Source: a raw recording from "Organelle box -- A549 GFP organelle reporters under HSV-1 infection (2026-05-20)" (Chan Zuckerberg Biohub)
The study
Live A549 human lung adenocarcinoma cells, each well carrying one of eight GFP-tagged organelle markers, were left uninfected or infected with mCherry-tagged herpes simplex virus 1 (HSV-1) at MOI 3. With this marker, 16 fields of infected well B5 and 9 of uninfected well A5 were filmed.

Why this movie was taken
It is one field of that collection, not selected for what it shows. Top left: GFP-tagged RPL36, a ribosome marker. Top right: label-free phase computed from brightfield, one plane. Bottom left: viral mCherry, which fills infected cells, one plane. Bottom right: Hoechst (DNA), one plane. Spinning-disk confocal; 8 frames at 0, 3, 6, 9, 12, 15, 18 and 21 h after virus was added; 0.349 µm per pixel. GFP is a maximum projection that may not span the whole cell depth. Fluorescence is shown with gamma 0.7 and fixed contrast, and the brightest parts can saturate. Bleaching, drift and focus are uncorrected. Cells can move, divide or detach unseen between frames; fields of one well may overlap and are not independent replicates.

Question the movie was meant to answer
Do the ribosome marker, the cells and their nuclei change over 21 h after virus is added, and how does any change relate in time to the viral mCherry signal?

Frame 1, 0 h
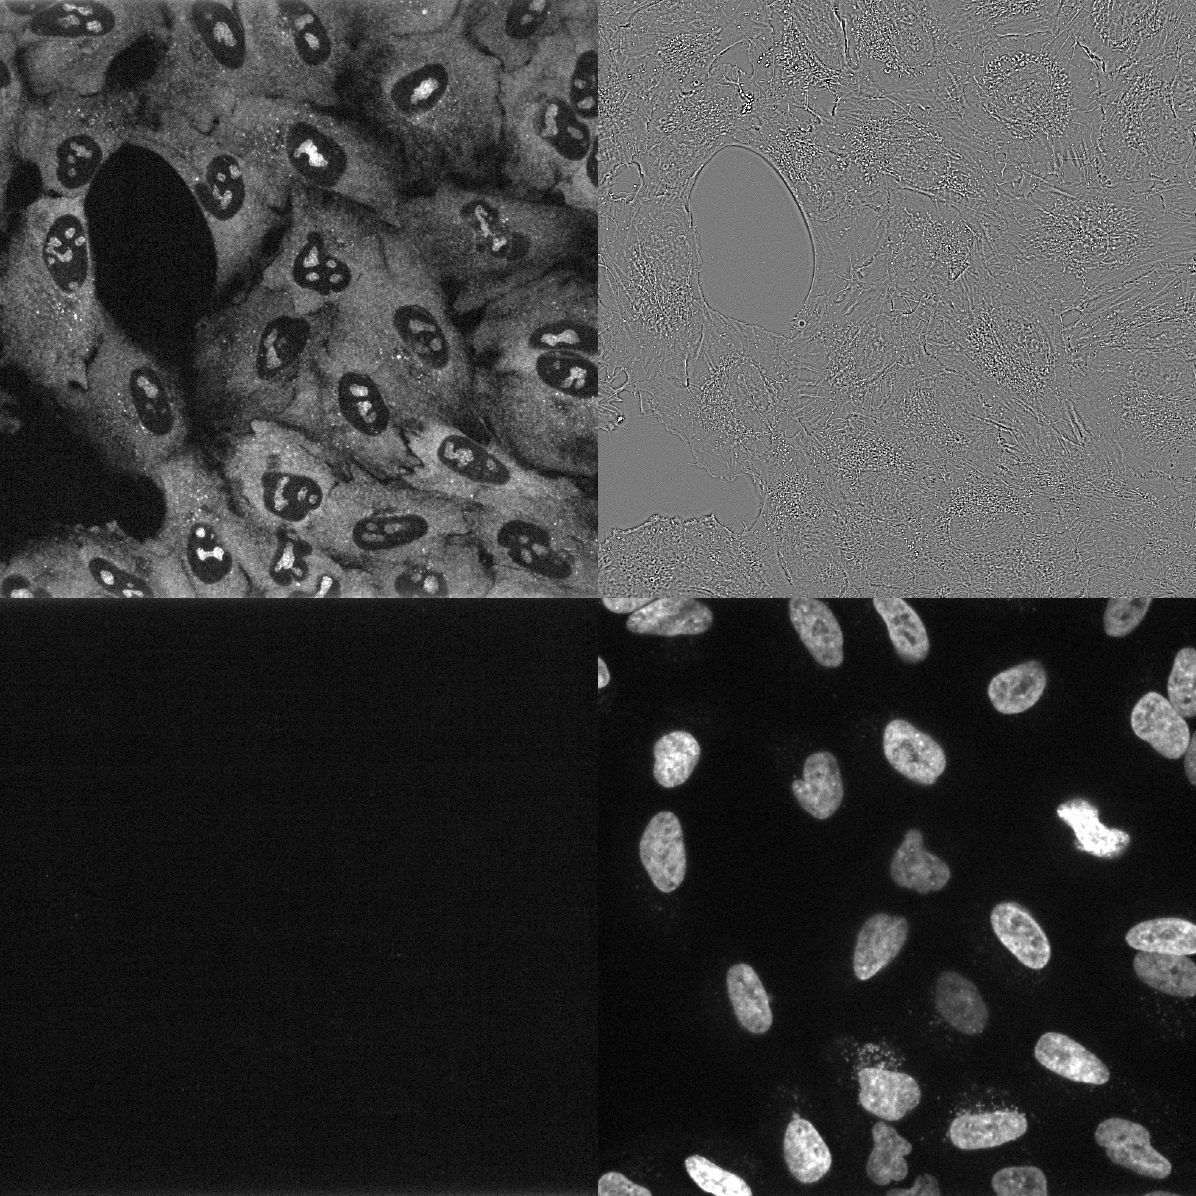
These A549 lung cells are running ordinary ribosome production, and the virus has left no readable mark yet. RPL36 is a protein of the large (60S) ribosomal subunit. It is made in the cytoplasm, imported into the nucleus, assembled onto rRNA in the nucleolus and exported within the subunit. The marker's distribution fits that route: nucleoli are bright and often lobed, nucleoplasm is dark, and the cytoplasm is filled with a fine haze, probably mostly ribosomes, although free RPL36-GFP would look similar.

Hoechst shows mostly smooth oval or indented nuclei with dark holes where nucleoli exclude DNA. One nucleus is much brighter and irregular, with less sharply defined nucleolar signal; it may be condensing chromatin for mitosis or be a stressed cell, and one frame cannot decide. Phase shows flat, spread cells with granular organelles around their nuclei, forming a nearly continuous sheet with a few open gaps.

The viral mCherry is at background, as expected before viral genes are expressed; this does not exclude particles already bound or entering. From other work, HSV-1 replicates DNA in the nucleus, displaces host chromatin, remodels nucleoli and degrades many host mRNAs while relying on host ribosomes. The movie asks whether nucleoli, cytoplasmic RPL36 and nuclei change, and whether before or after mCherry rises.

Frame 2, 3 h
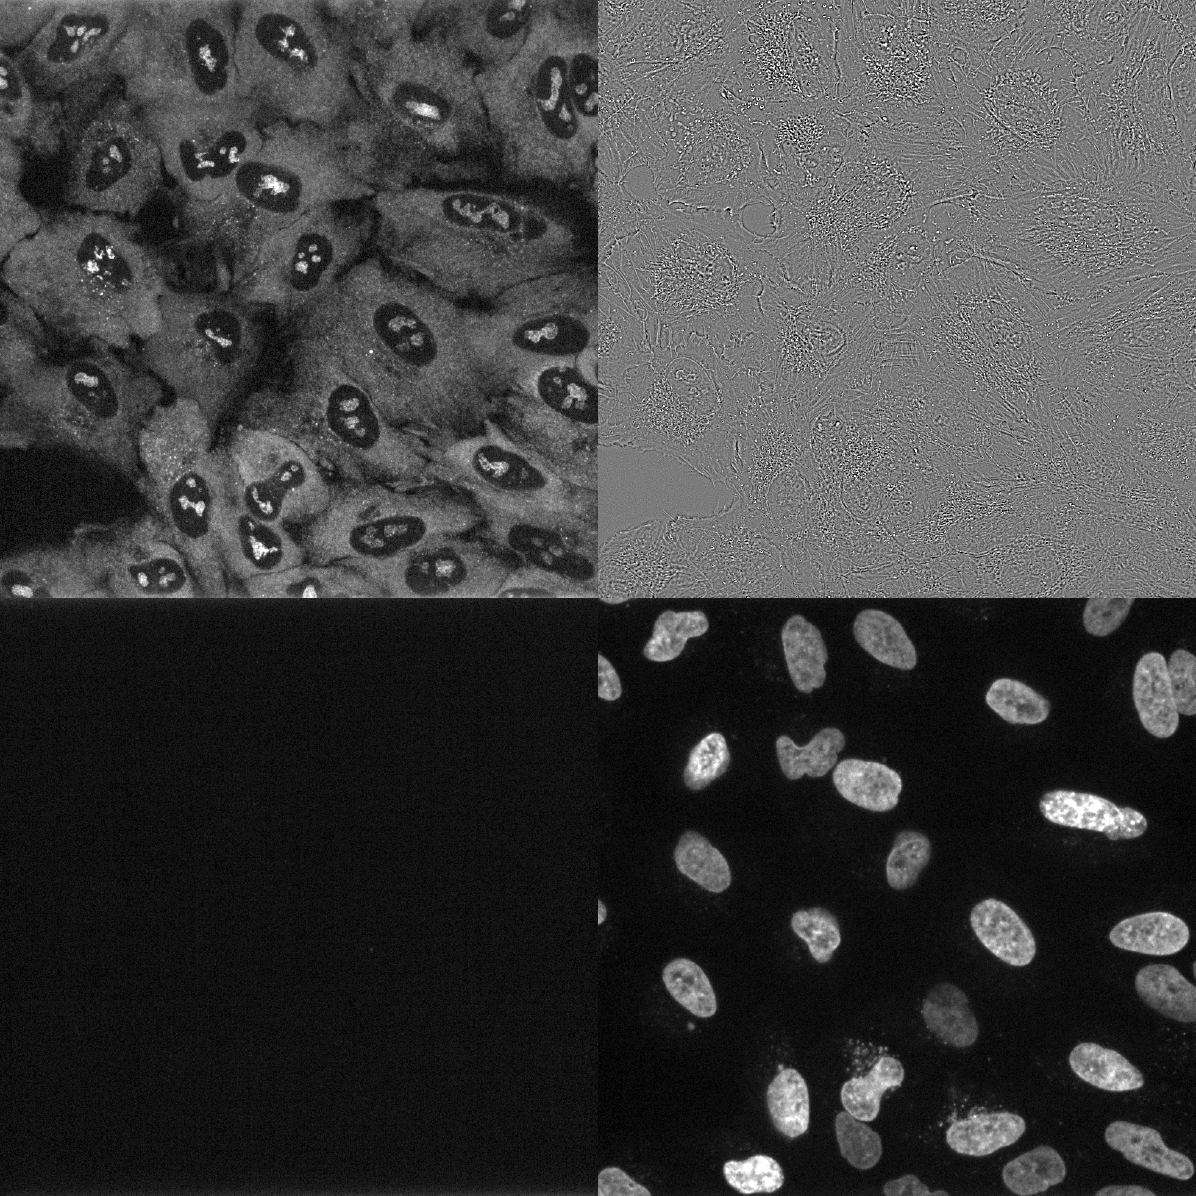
The cells are still migrating and making ribosomes, with no readable effect of the virus at 3 h. Neighbouring cells have crawled into the large oval gap and covered nearly all of it, leaving only small openings, and the gap at the sheet's edge has narrowed. This takes working actin and adhesions, so the cells are not visibly impaired.

RPL36 remains concentrated in lobed nucleoli against dark nucleoplasm, so 60S assembly is probably continuing. The cytoplasmic haze looks slightly dimmer, which bleaching, focus or cell spreading could explain as well as ribosome loss.

The very bright nucleus noted earlier is now elongated, with bright chromatin foci, a small lobe at one end and distinct nucleoli. It is therefore in interphase, and with no separate daughter nucleus evident, the mitosis reading is weaker; an abnormal nucleus is more likely.

Viral mCherry is still at background. Entry and early gene expression may be under way, but this reporter does not show them.

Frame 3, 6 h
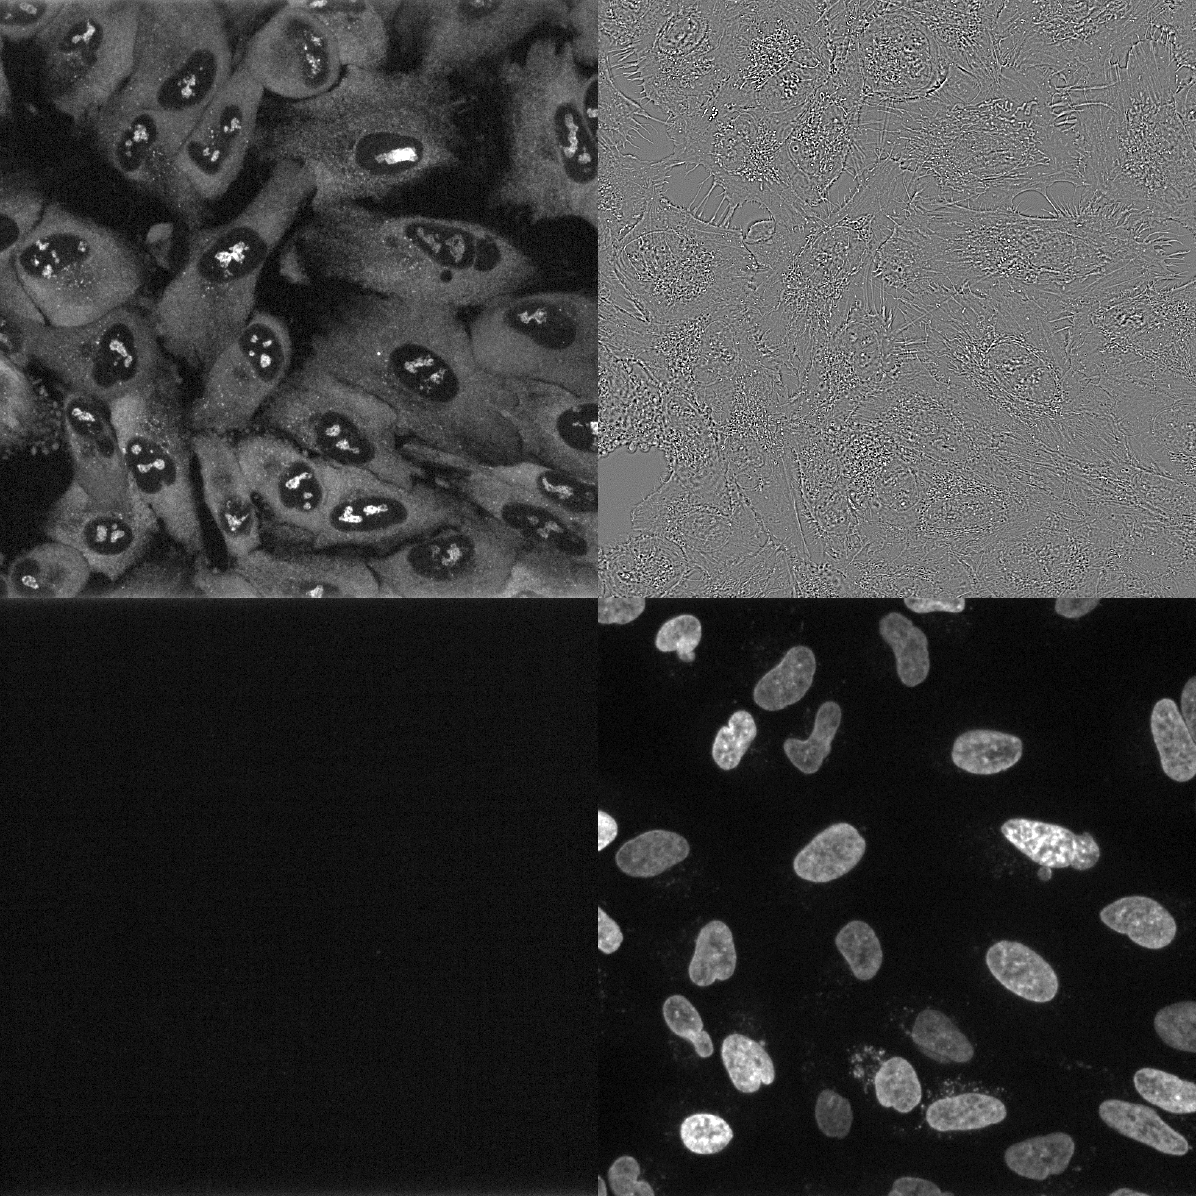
The cells are now pulling back from one another, reversing some of the gap closure seen by 3 h. Phase shows concave edges with comb-like fibres spanning new openings. These are probably retraction fibres, left where adhesions hold while the cell body contracts, and several cells have become narrower. The gap at the sheet's lower edge still shrank, so migration continues. Uninfected fields show no such turn: from 3 to 6 h their cover held steady or rose. The retraction therefore goes with infection, although only one well of each kind was filmed.

Nucleoli still hold RPL36 but are more compact: they fill about 12% of the nucleus against 15% at 0 h. That loss of roughly a quarter compares with under a tenth in uninfected cells, so it is probably early nucleolar remodelling. In a rounded cell near the upper margin the nucleolus has become a string of granules, although speckled nucleoli also occur without virus.

The abnormal bright nucleus now has a distinct lobe and a small DNA body beside it, which resembles a micronucleus; both largely exclude RPL36. Most other nuclei retain chromatin texture, without obvious marginalisation.

Viral mCherry remains at background, so retraction and nucleolar compaction precede detectable reporter.

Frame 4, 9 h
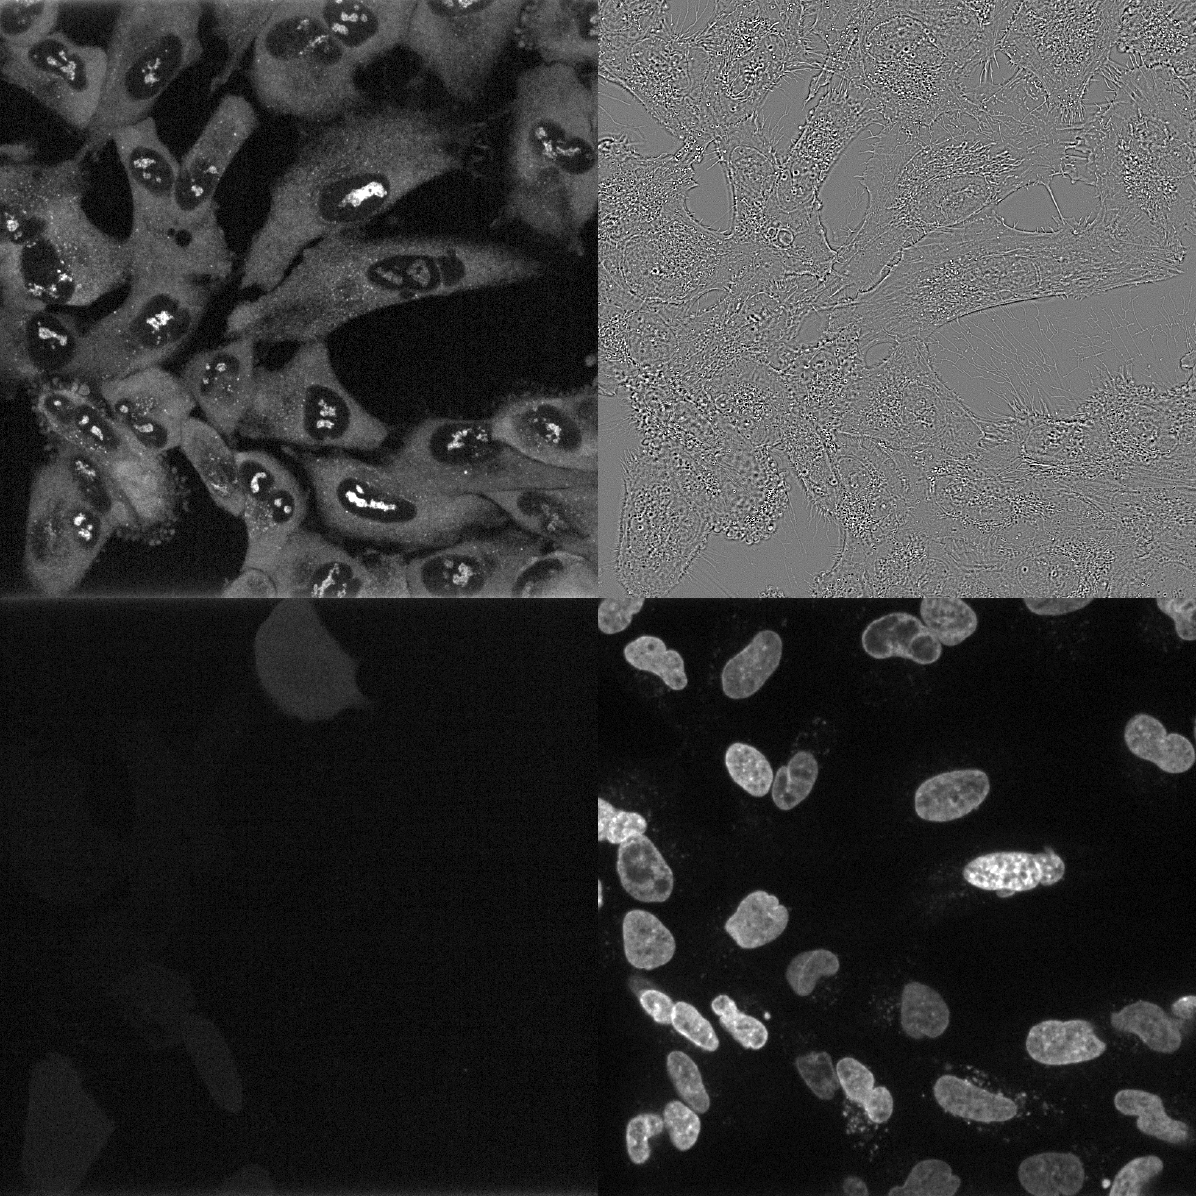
Viral gene expression is now readable in a minority of cells, and some nuclei are being reorganised. Faint mCherry first appears in this interval, clearest in one cell at the sheet's upper margin and weaker in others. In that brightest cell one nucleus has become hollow, with Hoechst confined to a thin rim and partitions. A faintly positive cell farther down has a similar nucleus. These DNA-poor spaces are probably viral replication compartments, whose growth elsewhere goes with host chromatin moving to the nuclear edge (PMC6832731); this movie does not label viral DNA.

Cell fusion has probably begun. In the middle of the left cluster, cells that lay apart at 6 h now form one body with at least three nuclei and no RPL36 border between them. Its very faint mCherry is even throughout and matches that of the adjoining cell with the hollow nucleus.

RPL36 still marks nucleoli in the hollow nuclei, but as scattered clusters, some near the rim, so nucleoli may be displaced or breaking up. Cytoplasmic RPL36 persists.

Retraction has accelerated: open space has doubled since 6 h, a wide gap bordered by retraction fibres separates former neighbours, and one rounded cell is blebbing. Uninfected sheets hold or gain cover over these hours. Many retracting cells lack detectable mCherry, so they may be infected before the reporter shows, or respond to infected neighbours.

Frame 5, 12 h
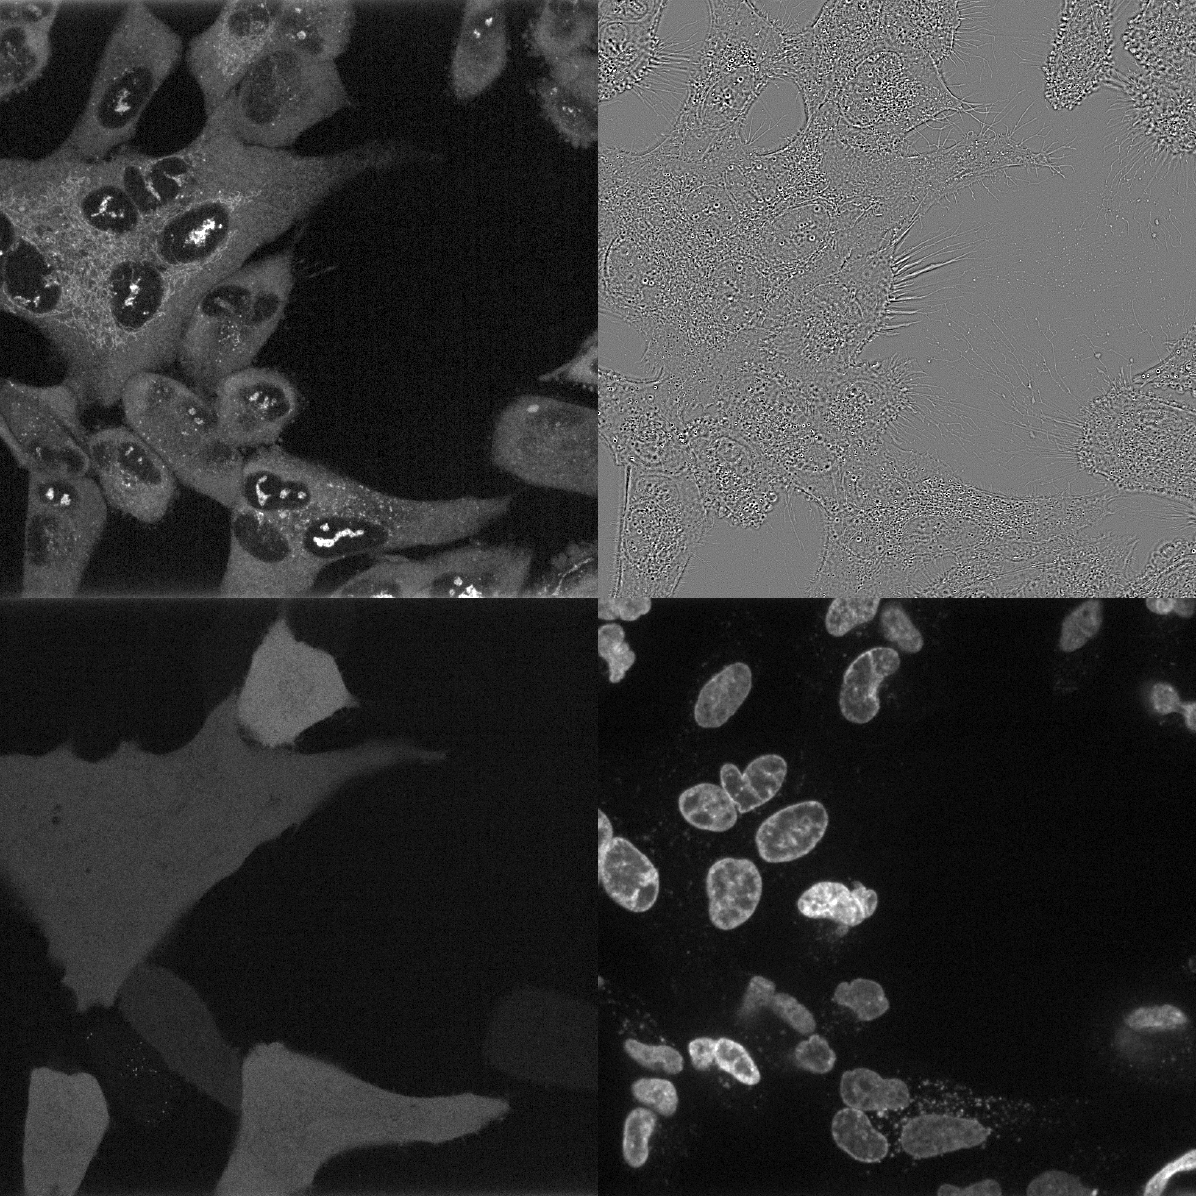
Fusion has now built large shared cells. At the left of the sheet, at least five nuclei share one body filled evenly with mCherry, with no internal borders in RPL36 or phase; the faint joined body of 9 h has grown and brightened several-fold. A second positive body below it holds three nuclei. Two of these lay in separate cells without visible mCherry at 9 h, and the Hoechst granules beside each now mingle, so this body too arose by fusion. From other work, HSV-1 gB with gD, gH/gL and gK at the cell surface can drive it (PMC8472851). Because cytoplasm mixes, mCherry no longer tells which nucleus made it.

Nuclei in the large syncytium have chromatin rims and DNA-poor spaces, so replication compartments have probably spread to most of them. Nucleoli still hold RPL36 as bright irregular strands, while cytoplasmic RPL36 is coarser and reticular around the nuclei, perhaps because organelles are reorganising. In the three-nucleus body, two nuclei keep bright nucleoli while the third is rimmed and nearly empty of RPL36, as if nuclei at different stages had been joined. In the brightest separate mCherry cell, nucleolar RPL36 has largely faded into the nucleoplasm, suggesting nucleolar breakdown.

The wide gap has grown. The cell with the abnormal nucleus has retracted strongly and its nucleoli have dimmed to a faint strand, yet its mCherry is at background, so neither change requires visible reporter.

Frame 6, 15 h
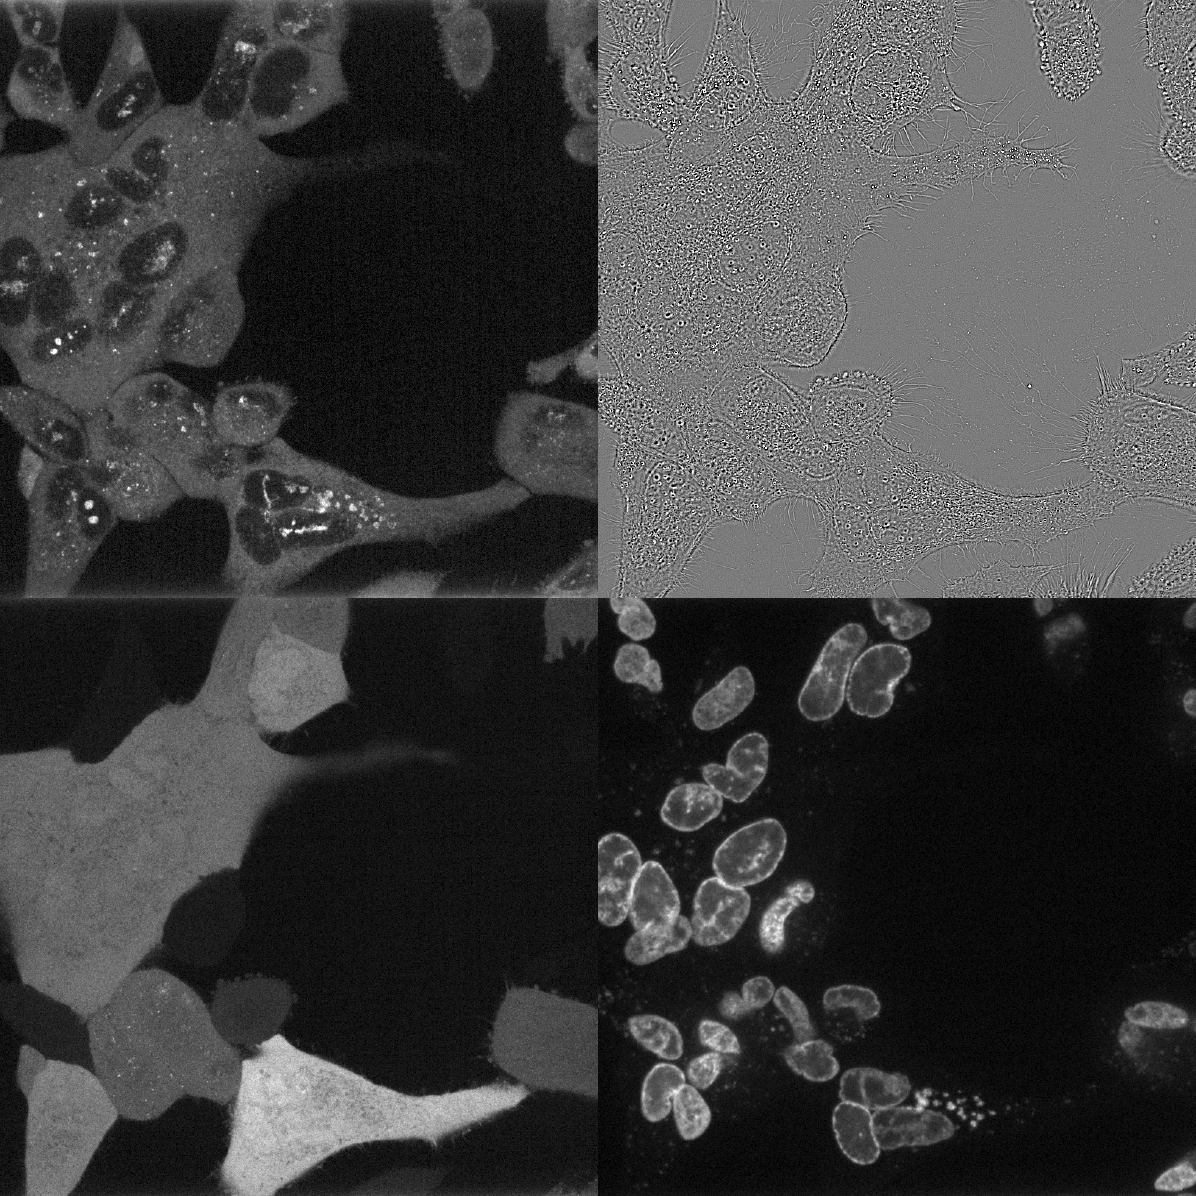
Fusion is spreading as viral expression rises. mCherry has about doubled in the large syncytium, whose border now runs without a visible break into a previously barely positive cell above. Below it, the faintly positive oval cell and a neighbour that held mCherry specks over very faint haze now share an even signal with specks. RPL36 still shows an arc between them, so the merger is probably recent. The abnormal-nucleus cell remains separate and only faintly positive, but RPL36 no longer outlines its nucleoli and lies in scattered puncta; in this cell retraction and nucleolar fading both came before clear reporter.

Most syncytial nuclei now have sharper chromatin rims and emptier interiors, consistent with expanding replication compartments. Their nucleolar RPL36 has dimmed into diffuse patches, and the cytoplasmic network has given way to even haze with puncta, so nucleoli are probably being dismantled while ribosomes persist. HSV-1 is known to disperse other nucleolar proteins (PMC13757682). In the separate upper cell the nucleoplasm is dark again, so its earlier filling did not last.

The three-nucleus cell is now the brightest for mCherry, yet two of its nuclei retain nucleolar strands. Beside them, RPL36 blobs coincide with Hoechst granules, possibly lysosomes or autophagic bodies.

